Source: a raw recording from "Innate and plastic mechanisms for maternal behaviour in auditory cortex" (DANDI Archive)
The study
The authors image calcium in excitatory or inhibitory neurons of the auditory cortex of female mice while playing tones, recorded pup distress calls, and calls morphed to be faster or slower. They ask how much of the cortex's sensitivity to pup calls is innate, and how pup experience and oxytocin shape it.

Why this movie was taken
It is one of many recordings, made to compare sound responses before and during co-housing with a mother and litter. This C57BL/6 virgin female is pup-naive, at baseline before co-housing. Pup calls morphed in tempo (changed inter-syllable interval) were played; the session name includes 61f, listed as a prototypical call, but the meaning of its numbers is not explained. Sound times are not stored. In vivo two-photon imaging of excitatory neurons, one grey panel; a cell brightens as calcium rises with firing. The indicator is not named. Raw rate 3.90625 Hz (0.256 s per frame); clip 0 to 58.62 s, 230 frames, from raw frames 1530-1763 of 2020. Five-frame running mean (1.3 s) and slight spatial smoothing blur brief events; fine flickering grain is photon noise. Fixed contrast; no motion or bleaching correction; scale and orientation unknown.

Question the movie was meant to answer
Which excitatory neurons, if any, change in brightness while morphed pup calls are played to a naive female, and when?

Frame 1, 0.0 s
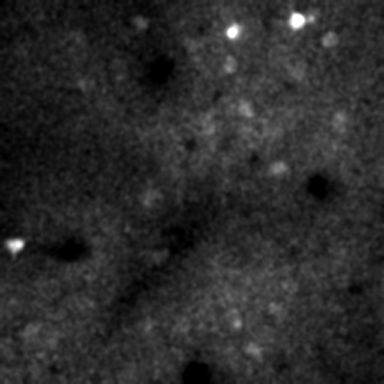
Excitatory neurons of the auditory cortex lie here in a dim felt of their own dendrites and axons, the neuropil, and at this moment few of them stand out. Sound-driven input from thalamus and neighbouring cortical cells depolarises these neurons. When they spike, voltage-gated channels admit calcium, the indicator brightens, and the signal then decays, typically over about a second, as calcium is pumped out. Blood carries no indicator, so the round dark gaps are probably vessels diving through the tissue, and the broad diagonal dark band is probably the shadow of a vessel above.

About ten cell bodies glow modestly above the neuropil, including several in the close-up, while three compact bodies are far brighter. One frame cannot tell firing from high resting calcium or heavy indicator expression; a steady glow would favour the latter, or an unhealthy, indicator-filled cell. Most neurons are probably present but too dim to separate from neuropil, as expected where cortical firing is sparse.

The experiment asks whether pup calls with altered syllable timing recruit any of these cells in a female that has never met pups. A response would be a cell rising above its own baseline, but without sound times, no rise can be assigned to a particular call.

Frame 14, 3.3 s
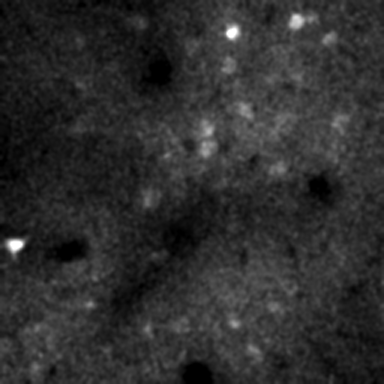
Two neighbouring excitatory neurons fire in turn. One, hidden in the neuropil at first, begins to brighten by about 1.3 s, peaks near 2.3 s and is already fading at 3.3 s, a rise and slower decay that fits a short burst of spikes followed by calcium clearance. The cell touching it brightens clearly only at 3.3 s. That lag of about a second is too long for one direct synapse, so separate inputs, possibly successive sounds, are more likely. A cell beside the shadowed band also rises and peaks near 1.5 s; most others do not join, as expected of sparse firing.

The very bright neuron at the field's edge is firing too. Its soma brightens until about 1.5 s, and its dendrites, including a separate stretch farther out, rise with it, peak near 1.3 s and fall to half within about half a second while the soma stays high. Back-propagating spikes, with faster calcium clearance in thin processes, explain this joint rise better than a change in focal depth. One of the two bright cells near the top fades over the interval, probably calcium falling after earlier firing, which argues against heavy expression alone; the other stays nearly steady.

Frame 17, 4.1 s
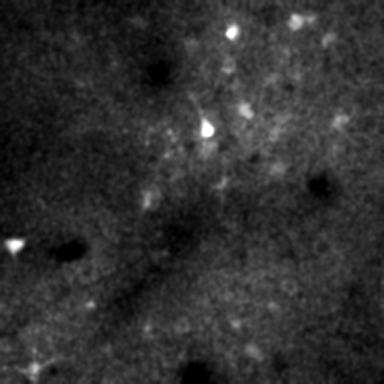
The central neuron, second of the touching pair, is now firing hard within a shared local event. Its cell body climbs from modest glow at 3.3 s to the top of the display range by 3.8–4.1 s, and a thin dendrite emerges from its tapered end, probably because spikes travel back into it and open calcium channels there. Its partner keeps fading as calcium is cleared.

Several other cells rise over the same interval: a neighbour beside the pair, a small body below it, fine puncta to its side, the cell beside the shadowed band, and far away a star-shaped neuron that reveals radiating dendrites. The neuropil brightens with them, by about a quarter of its display brightness around the pair and progressively less with distance, while the far lower side of the field barely changes. Neuropil signal mainly reports the pooled activity of many axons and dendrites [PMC5519560], so a large local population is probably active, although scattered light from bright somata may add to it. A general gain in brightness would not spare part of the field. Shared input, perhaps a sound, could drive this patch, but so could a spontaneous event. The running average hides the true firing order.

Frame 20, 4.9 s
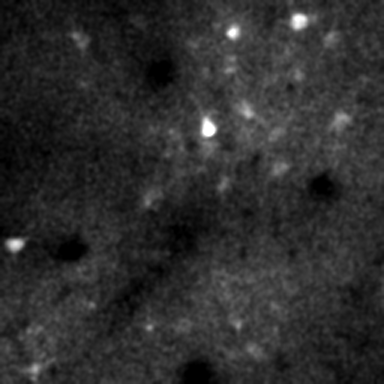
The central neuron holds high calcium: its cell body stays at the top of the display range, so whether it is still spiking or beginning to clear calcium cannot be read. Its dendrite fades while the soma stays bright. Thin dendrites, with more membrane per volume, usually clear calcium faster, but a focal change could also hide it. The neuropil around it falls back from its peak at about 4.1 s, so the shared local event is ending.

Two other neurons brighten late. One near the top, already glowing, grows clearly brighter by 4.9 s; another, beyond the vessel on the far side of the field and nearly invisible at 4.1 s, emerges faintly at 4.6 s and plainly at 4.9 s. Both may be starting to fire as the earlier group subsides.

The tissue also slides sideways, by about a tenth of a soma's width or slightly more, beginning near 4.4 s; fine puncta soften and the bright edge neuron loses its triangular shape. The star-shaped neuron rose before this movement began, so firing still explains its rise, but the movement may hasten the fade of its dendrites.

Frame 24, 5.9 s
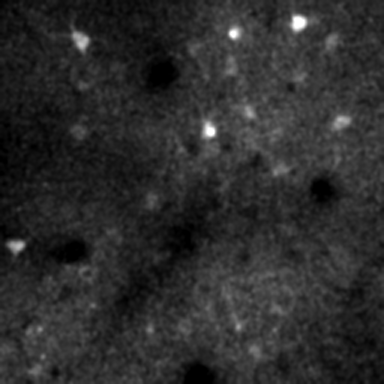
The neuron beyond the vessel is now firing strongly. Its soma brightens at every step from 4.9 to 5.9 s, and thin dendrites appear at its corners as it does. Sustained spiking that outpaces calcium clearance would produce this climb. A second, fainter body on the same side of the vessel begins to rise behind it, from about 5.6 s. The tissue goes on sliding rather than returning to where it lay, and the edge neuron regains its triangular outline, so a changing plane may help expose both cells, though the steep rise of the first favours firing.

Meanwhile the central neuron has begun to recover. Its saturated core shrinks and its tapered end dims, as expected when spiking slows and calcium is pumped out, though the display ceiling hides when the decay began. The star-shaped neuron near the lower edge and two dim cells below the central one also fade, but they may be partly leaving focus.

Faint rings emerge in two places, probably somata with indicator-poor nuclei. They could reflect refocusing as easily as activity. The neuropil has settled close to its resting level, so this firing passes between sparse, distant cells without a shared event.

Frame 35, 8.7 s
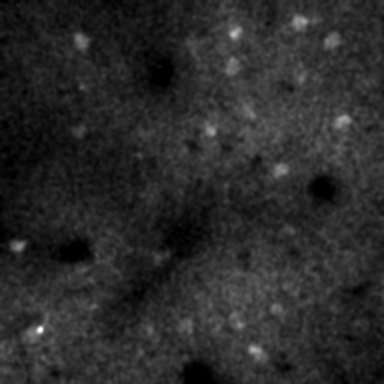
The neurons that fired earlier are recovering while activity passes to others. The central neuron falls below the display ceiling by 6.9 s and reaches a modest glow by 8.7 s, a decay over two to three seconds that fits calcium pumping after a burst, perhaps with some late spikes. The bright neuron near the top, which flared at 4.9 s, fades at a similar pace, and the neuron beyond the vessel dims and loses its dendrites.

A neuron near the lower edge takes over: faint at 6.4 s, it brightens sharply by 6.9 s, peaks around 7.4–7.9 s, then declines. At 8.2 s a small punctum lights up beside a dim cell body in the lower corner and reaches the display ceiling by 8.7 s. The dim soma brightens in step with it and a thin process extends from the punctum, so the punctum is probably the base of a dendrite of that same neuron, lying closer to the focal plane than its soma.

Several somata sharpen slowly while the edge neuron softens, so focal drift probably continues and exaggerates some of the fades. These staggered onsets still show no common response.

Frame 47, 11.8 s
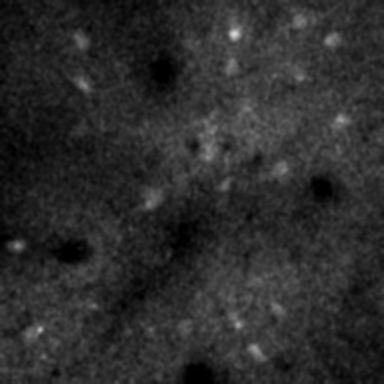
Activity passes to a new set of neurons, and toward the end several rise close together. One neuron beside the shadowed band, hidden at 8.7 s, appears by 9.7 s, brightens at 10.2 s, dims slightly, then brightens again by 11.8 s, as two bouts of spiking with incomplete calcium clearance between them would do. The neuron near the lower edge that fired near 7.7 s has a second, weaker bout near 10.8 s.

Between 11.3 and 11.8 s, the partner just below the central neuron, a small body below that, an elongated cell under the neuron beyond the vessel, and the bright cell near the top all brighten. The neuropil begins to rise with them, by about a tenth around the central cluster and more on the side beyond the vessel, while the far lower side does not. This second local event suggests shared input, perhaps a call, but a spontaneous event would look the same. The unchanged regions rule out a general gain.

The bright punctum in the lower corner stays high until about 10.8 s, then fades, and the soma beside it dims more modestly over the same second. This fits calcium clearance after their shared bout, with faster loss in the smaller compartment.

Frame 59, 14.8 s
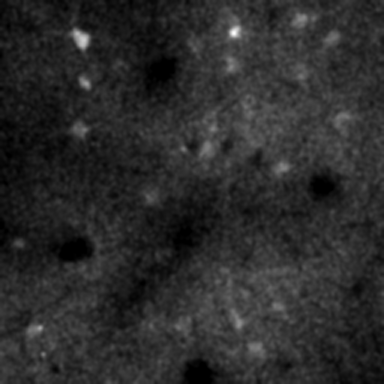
The partner below the central neuron, which fired near 2.3 s, gives the clearest response here, as part of a second shared local event. Its soma brightens by 12.3 s, peaks near 12.8–13.3 s and is fading by 14.3 s, as expected when a short burst loads calcium that is then pumped out. The neuropil peaks near 12.4 s, up by about 15% around the cluster and by about a quarter beyond the vessel, while the far lower side stays level; a small body below the partner and the neuron beside the shadowed band are high at the same time, and the latter then fades as its second bout ends. The small dark gaps flanking the partner keep their place, so firing explains the event better than movement.

The three cells beyond the vessel then rise in a staggered run. The elongated one dims, then brightens as a compact body by 13.8 s; the neuron above it, which fired near 5.9 s, climbs steeply from 14.3 s to the display ceiling with thin processes at its corners; and the faint lowest one emerges with it. Such a sequence could be local firing, though slight refocusing may help. Without sound times, neither episode can be tied to a call.

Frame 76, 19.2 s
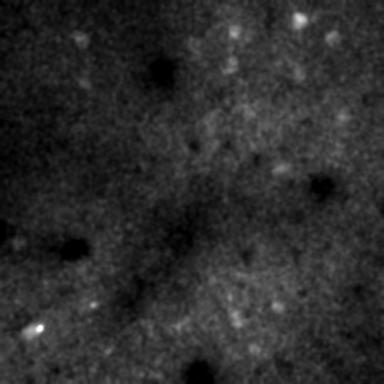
The three neurons beyond the vessel now lose signal in turn. The brightest is still high at 15.6 s, then dims over about two seconds; the lowest almost vanishes by 17.7 s. Calcium clearance fits this pace, but a vessel gap at the tissue edge enlarges as other outlines change, so loss of focus probably adds to the shared fade. The partner below the central neuron, which peaked near 13 s, and the cell beside the shadowed band also sink into the neuropil.

Two distant neurons gain signal at different times. In the lower corner, the punctum seen earlier reaches the display ceiling by 15.6 s, peaks near 16.6 s, dips slightly and recovers by 18.4 s, and the adjoining soma brightens and dips in step with it. This shared time course, which neighbouring neuropil does not follow, suggests one neuron firing repeatedly, with the punctum probably the base of its dendrite. Near the opposite upper corner, a neuron dims, then rises abruptly between 17.7 and 18.4 s while its neighbour barely changes, which favours a burst of firing. Their offset onsets again show no shared response.

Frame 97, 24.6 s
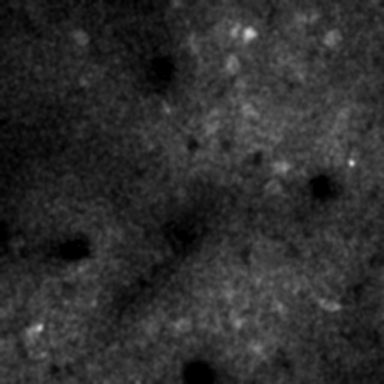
Activity again passes between single neurons. The uppermost cell of the trio beyond the vessel, its brightest member in the earlier run, flares alone: it rises from 19.5 s, peaks near 20.5 s and fades by 22.8 s. Because the other two, including the once-elongated cell just below it, do not return with it, a burst of firing fits better than focus. The neuron near the opposite corner, which rose at 18.4 s, meanwhile sinks nearly to neuropil level.

Beside the bright cell near the top, a hidden neuron emerges at 22.8 s and peaks near 23.8 s, when a thin, beaded dendrite appears to run from it. The dendrite is gone by 24.6 s while the soma stays bright, probably because thin processes clear calcium faster.

The lower-corner punctum dips at 21.0 s, recovers by 22.0 s, then fades, and its soma follows the same course, suggesting separate bouts of one neuron. Another punctum, near the vessel, becomes bright at 24.6 s and could be a dendrite. An elongated cell toward the lower side of the field emerges slowly from about 23.5 s. Ring-shaped somata also appear nearby, but outlines are sharpening across the field, so refocusing may reveal them.

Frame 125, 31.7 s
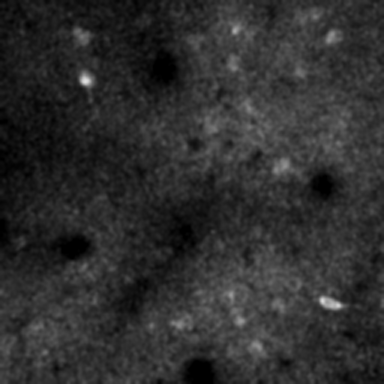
The cortex passes through a quiet spell, then three neurons become active at two separate times. By 25.9 s the neuron near the top has faded level with its neighbour, and the puncta in the lower corner and near the vessel have dimmed, as expected when calcium is cleared after firing. No strong new response appears by 26.9 s.

A neuron near the lower edge then becomes active: it creeps up from about 26 s, steepens to a peak near 28.4 s, and decays over about three seconds, still faint at 30.5 s. Such a slow build-up suggests several spikes spread over a second or two rather than one brief burst.

Between 30.5 and 31.7 s, two widely separated neurons rise together. One is the once-elongated cell beyond the vessel, barely visible before, which lights up with a thin dendrite trailing from it. The other, an elongated cell that had already been brightening in steps, approaches the display ceiling and shows a fine process at its tip. The neuropil around this second cell also rises by about a tenth, and elsewhere by a few percent. Common input, perhaps a call, could drive this, but so could a spontaneous event. The tissue has shifted slightly, so focus may help, though the steep somatic rises favour firing.

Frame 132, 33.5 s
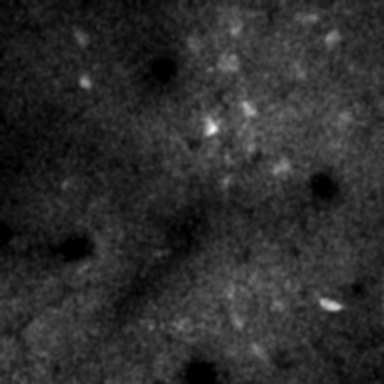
Activity hands over from the two distant neurons that rose together to the central cluster. Neuropil brightening peaks near 32.3 s, by about 12% around the elongated cell and beyond the vessel, where the two neurons lie, and by about 5% elsewhere, then subsides by 33.5 s; it is the most widespread shared event so far, and scattered firing alone would not produce it. The neuron with the trailing dendrite stays bright until about 32.3 s, then dims to a modest glow and loses its dendrite, as expected when firing stops and calcium is pumped out. The elongated cell dims only slightly, perhaps because it kept spiking.

In the cluster, the neighbour brightens by 33.0 s and the central neuron itself, silent since its first burst, climbs steeply from neuropil level to near the display ceiling by 33.5 s, while a small body below emerges faintly. Close, near-simultaneous onsets suggest shared local or sound-driven input. However, the tissue slides back slightly from about 32.5 s, one of the dark gaps beside them vanishes and lower cells lose their outlines, so the focal plane has probably shifted. Focus may exaggerate these changes, but the central neuron's steep rise comes after that shift began, which favours a burst of spikes.

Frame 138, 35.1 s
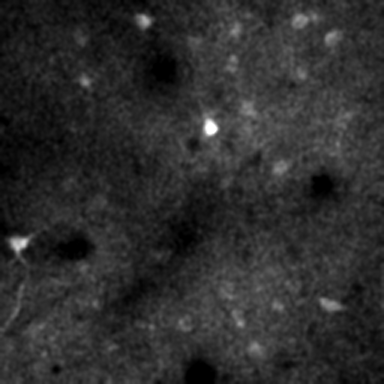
Two distant excitatory neurons become active together while the central neuron intensifies. One, beside a vessel at the tissue edge, is barely visible at 34.0 s. By 34.6 s its triangular soma shows short processes and a separate stretch of dendrite farther out, and all brighten to 35.1 s. Back-propagating spikes probably load the soma and dendrite with calcium together, and the dendrite's missing middle stretch probably lies out of plane. Averaging alone could turn an abrupt onset into this one-second climb.

A neuron near the top, hidden at 33.5 s, rises over the same period. The central neuron reaches the display ceiling and shows a thin process, while its neighbour fades, which suggests separate firing rather than shared gain. The elongated cell finally dims, probably as its spiking ends.

The edge vessel gap shrinks and ring-shaped somata sharpen elsewhere, so refocusing probably helps expose the edge neuron. Shared sound input remains possible, but coincidence does too.

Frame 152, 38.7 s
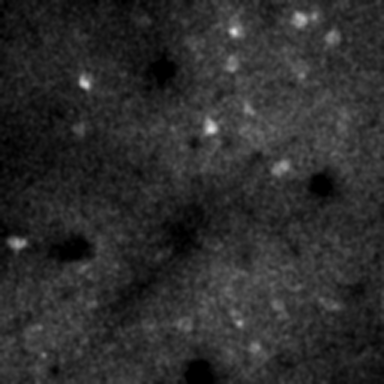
The earlier group clears its calcium while new cells fire in two waves. The edge neuron peaks near 35.6 s. Its long dendrite has halved by about 36.0 s and is nearly gone by 36.4 s, while the soma needs about two seconds to halve. Because the tissue barely moves meanwhile, faster calcium clearance in thin processes is the better explanation, though a small axial focal change cannot be excluded. The central neuron stays near the display ceiling until about 37.4 s, then fades, and the hidden neuron near the top disappears.

One of the bright upper-corner cells peaks near 36 s. Between 36.3 and 37.4 s an upper neuron brightens sharply, as does the small body beside that corner cell. A short row of puncta beside the central neuron lights up with them and is gone by 38.7 s. These are probably varicosities on an axon or a beaded dendrite whose parent cell cannot be identified. The neuropil rises with this wave by a few percent over most of the field, a weak sign of shared activity.

At 38.7 s, the once-elongated neuron across the vessel brightens abruptly and another emerges below it. Their shared onset could reflect common input; the neuropil rises only around them.

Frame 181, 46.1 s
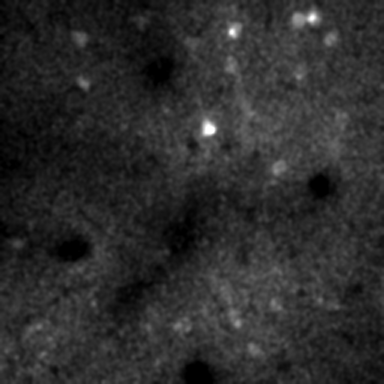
The group across the vessel completes a shared burst, then its members clear calcium at different rates. By 39.9 s the bright neuron reaches the display ceiling, the one below it strengthens, and a third, the uppermost of this same trio, appears above; the neuropil among them brightens too, by about a tenth, while distant cells barely change. Local shared input or a sound common to their tuning is therefore more likely than a general gain. The lowest neuron nearly vanishes by 42.5 s and the middle one falls to a modest glow. The uppermost dims by 41 s, then rises again to about its first height at 42 s, so it fires a second bout alone.

From about 42 to 44 s a second set brightens. The bright cell near the top climbs to the display ceiling near 44 s, both cells of the upper-corner pair rise, the hidden neuron above the vessel flares briefly near 42.8 s, and the central neuron gains, with a dip on either side near 41.5 and 45.3 s. The central neuron is brightest at 46.1 s, which fits repeated bouts of spiking. By then the small corner body has overtaken its dimming neighbour, so those two part ways. The edge neuron sinks nearly to neuropil level.

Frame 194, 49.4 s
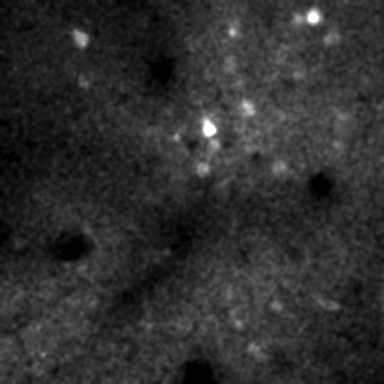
A local group around the central neuron switches on together. The central neuron itself stays at the display ceiling throughout, which implies continued or repeated spiking since calcium would otherwise be clearing. Between 48.9 and 49.4 s a neighbour brightens sharply from a faint patch, while two small bodies on the central neuron's other side and a small punctum emerge from the neuropil. The neuropil itself is rising with them, by about 14% around the cluster at 49.4 s and by about a tenth in the lower corner near the edge neuron, but hardly at all on the opposite lower side. The dark gaps nearby largely keep their places, so shared firing, from local connections or a common input such as a call, fits better than focus or a general gain. The averaging hides who fired first, and the ceiling hides whether the central neuron joined.

Elsewhere activity is independent. The upper neuron across the vessel climbs from 47.6 s, peaks near 48.4–48.9 s and begins to fade, while the cell below it only dims; their earlier shared burst is not repeated. The small upper-corner body reaches the ceiling by 48.9 s as its neighbour declines. Some lower-field outlines soften, so slight focal drift probably persists.

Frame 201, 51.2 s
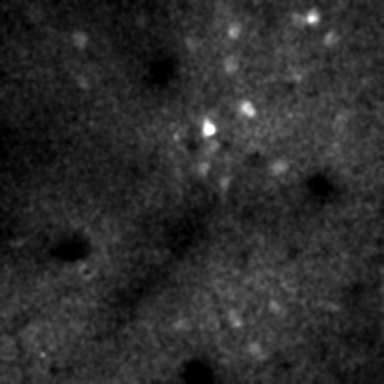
The local group around the central neuron fires as a short shared burst, then clears its calcium. The neighbour that began to rise at 49.4 s nears the display ceiling at 49.9–50.2 s and shows a thin dendrite, while the two small bodies below and the side punctum peak with it. The central neuron's dendrite strengthens at the same time, so it probably joined the burst even though its saturated soma hides this. Another body beside the shadowed band emerges by 49.9 s and peaks within about a quarter of a second of the rest.

The neuropil peaks with them near 50.1 s, by about a fifth among these cells, about a tenth across the rest of the upper field and about 16% in the lower corner near the edge neuron, yet it stays almost level on the opposite lower side. Many local axons and dendrites are therefore probably active together, as common input, perhaps a call, or a spontaneous population event would produce; a general gain would not spare one region, and the tissue hardly moves.

By 51.2 s the neuropil is back at its resting level, both dendrites are gone and the small bodies are fading, while the two brightest somata still hold high calcium. Meanwhile, the neuron across the vessel fades steadily, finishing its earlier bout.

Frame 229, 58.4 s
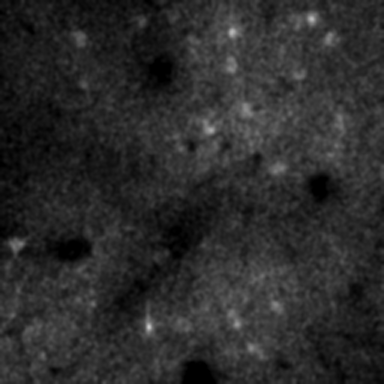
The local group around the central neuron winds down, and its two brightest members part ways. The central neuron leaves the display ceiling and dims to a modest glow by about 57.6 s. Several seconds is slow for clearance alone, so dwindling spiking probably prolonged it; a slight upturn by 58.4 s may be a new bout beginning. Its neighbour had largely faded by 52.5 s, then flares again by 54.8 s and decays. Because the central neuron keeps dimming meanwhile, this second bout is separate firing rather than shared gain. The small bodies below sink into the neuropil.

The small upper-corner body peaks near 53.5 s before fading, while the faint neuron above the vessel, which has flared before, appears by 54.8 s and recedes.

At 58.4 s two separated neurons light up together: the triangular edge neuron with its distant stretch of dendrite, and a small body near the lower edge with a thin process. Common input, perhaps a call, is possible. Small changes in vessel outlines and dark gaps mean focus may help expose them, but the dendrite rises in step with its soma, as it did at 35 s, which favours firing. Without sound times, neither response can be assigned.

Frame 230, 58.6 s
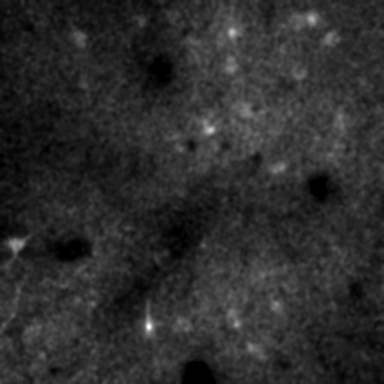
The two separated neurons that lit up together are still gaining calcium, so both are probably still firing, or fired so recently that the running average is still catching up. In a quarter of a second the triangular edge neuron brightens and shows short dendrites at its corners, and its distant stretch of dendrite becomes a continuous beaded line. The small body near the lower edge nears the display ceiling as its process strengthens. Back-propagating spikes could load soma and dendrites together. The central neuron also turns up again slightly, and the neuropil recovers by several percent in some regions but not others. Most other somata hold level or dim slightly and the vessels keep their places, so firing explains the rise better than focus.

The clip ends before either cell recovers. Across it, this naive female's cortex shows sparse, staggered bursts in single cells, punctuated by a few brief events in which neuropil and several neurons brighten together over part of the field, near 4, 12, 32 and 50 s. Shared onsets like these may reflect a call, but spontaneous activity remains equally possible without sound times.

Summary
Sound-driven and local synaptic input can make auditory cortical excitatory neurons spike. Spikes admit calcium, the indicator brightens, and the signal fades as calcium is cleared. In this movie, most firing was sparse and passed between single cells and small groups. The central neuron rose to the display ceiling by 3.8–4.1 s, had recovered by 8.7 s, and was active again from 33.3 s, in repeated bouts, until it dimmed by about 57.6 s. Other cells flared singly, including one near the lower edge (about 7.7 s) and one near the top (23.8 s). The edge neuron fired with its dendrites at about 1.5 s, sank away, then fired again at 35 s and 58.4–58.6 s. Three neurons across the vessel rose in sequence near 14–15 s and together near 39–40 s. Four brief events, near 4.1, 12.4, 32.3 and 50.1 s, were wider: the neuropil brightened by up to about a quarter over part of the field, and several neurons rose with it in the first, second and last, two in the third. None covered the whole field evenly, which rules out a general gain. Small shifts of the tissue, mainly in the first 7 s and near 32–33 s, probably exaggerated some rises and fades.

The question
The movie answers this partly. It shows which cells changed and when: the central neuron and its neighbours (2.3–4.9, 12–14, 33.5 and 49.4–51.2 s), the group across the vessel (about 6, 14–15, 20, 32, 39–40 and 48 s), the upper-corner pair (5.6, 19, 36, 42–44 and 49–54 s), and the edge neuron (1.5, 35 and 58.6 s), with a lower-edge body rising alongside it at the end. It does not show that pup calls caused any change, because sound times are missing and spontaneous firing looks the same. In a frequency-sweep recording from the same mouse, neuropil brightens over most of the field every 10.2 s, as a response locked to a regular stimulus would. Here the shared events follow no detectable fixed interval. That gives no positive evidence for sound-locking, but it does not exclude responses to only some calls. Saturation, averaging and focal drift also limit response size and onset. Nothing here can separate call tempos, or innate from experience-dependent sensitivity.

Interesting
1. Neurons around the central cell and the neuropil among them brightened together near 4, 12 and 50 s, with different members taking part; three of them also rose near-simultaneously at 33 s. They may form a local ensemble with shared input or mutual connections. Confidence is moderate for shared activity, since the neuropil rise is spatially patterned, but low for its cause, and the tissue moved at 33 s. Test with faster, motion-corrected imaging during silence and repeated calls, then stimulate one member optically.

2. Dendrites lit up with several somata and faded first. The edge neuron's dendrite rose with its soma near 1, 35 and 58 s; after the 35 s peak it halved in about 0.6 s while the soma took about 2 s, with little sideways movement. Thin processes may clear calcium faster after back-propagating spikes. Confidence is moderate, because a small axial focal change could still contribute. Test by imaging several depths with a structural marker.

3. A punctum beside a dim soma in the lower corner peaked near 9.5, 16.6, 18.4 and 22.3 s, and the soma rose and fell with it each time while nearby neuropil did not. It is probably the base of a dendrite of that same neuron, not an independently active compartment. Confidence is moderate. Test with sparse labelling, reconstruction and drift-corrected imaging at higher magnification.

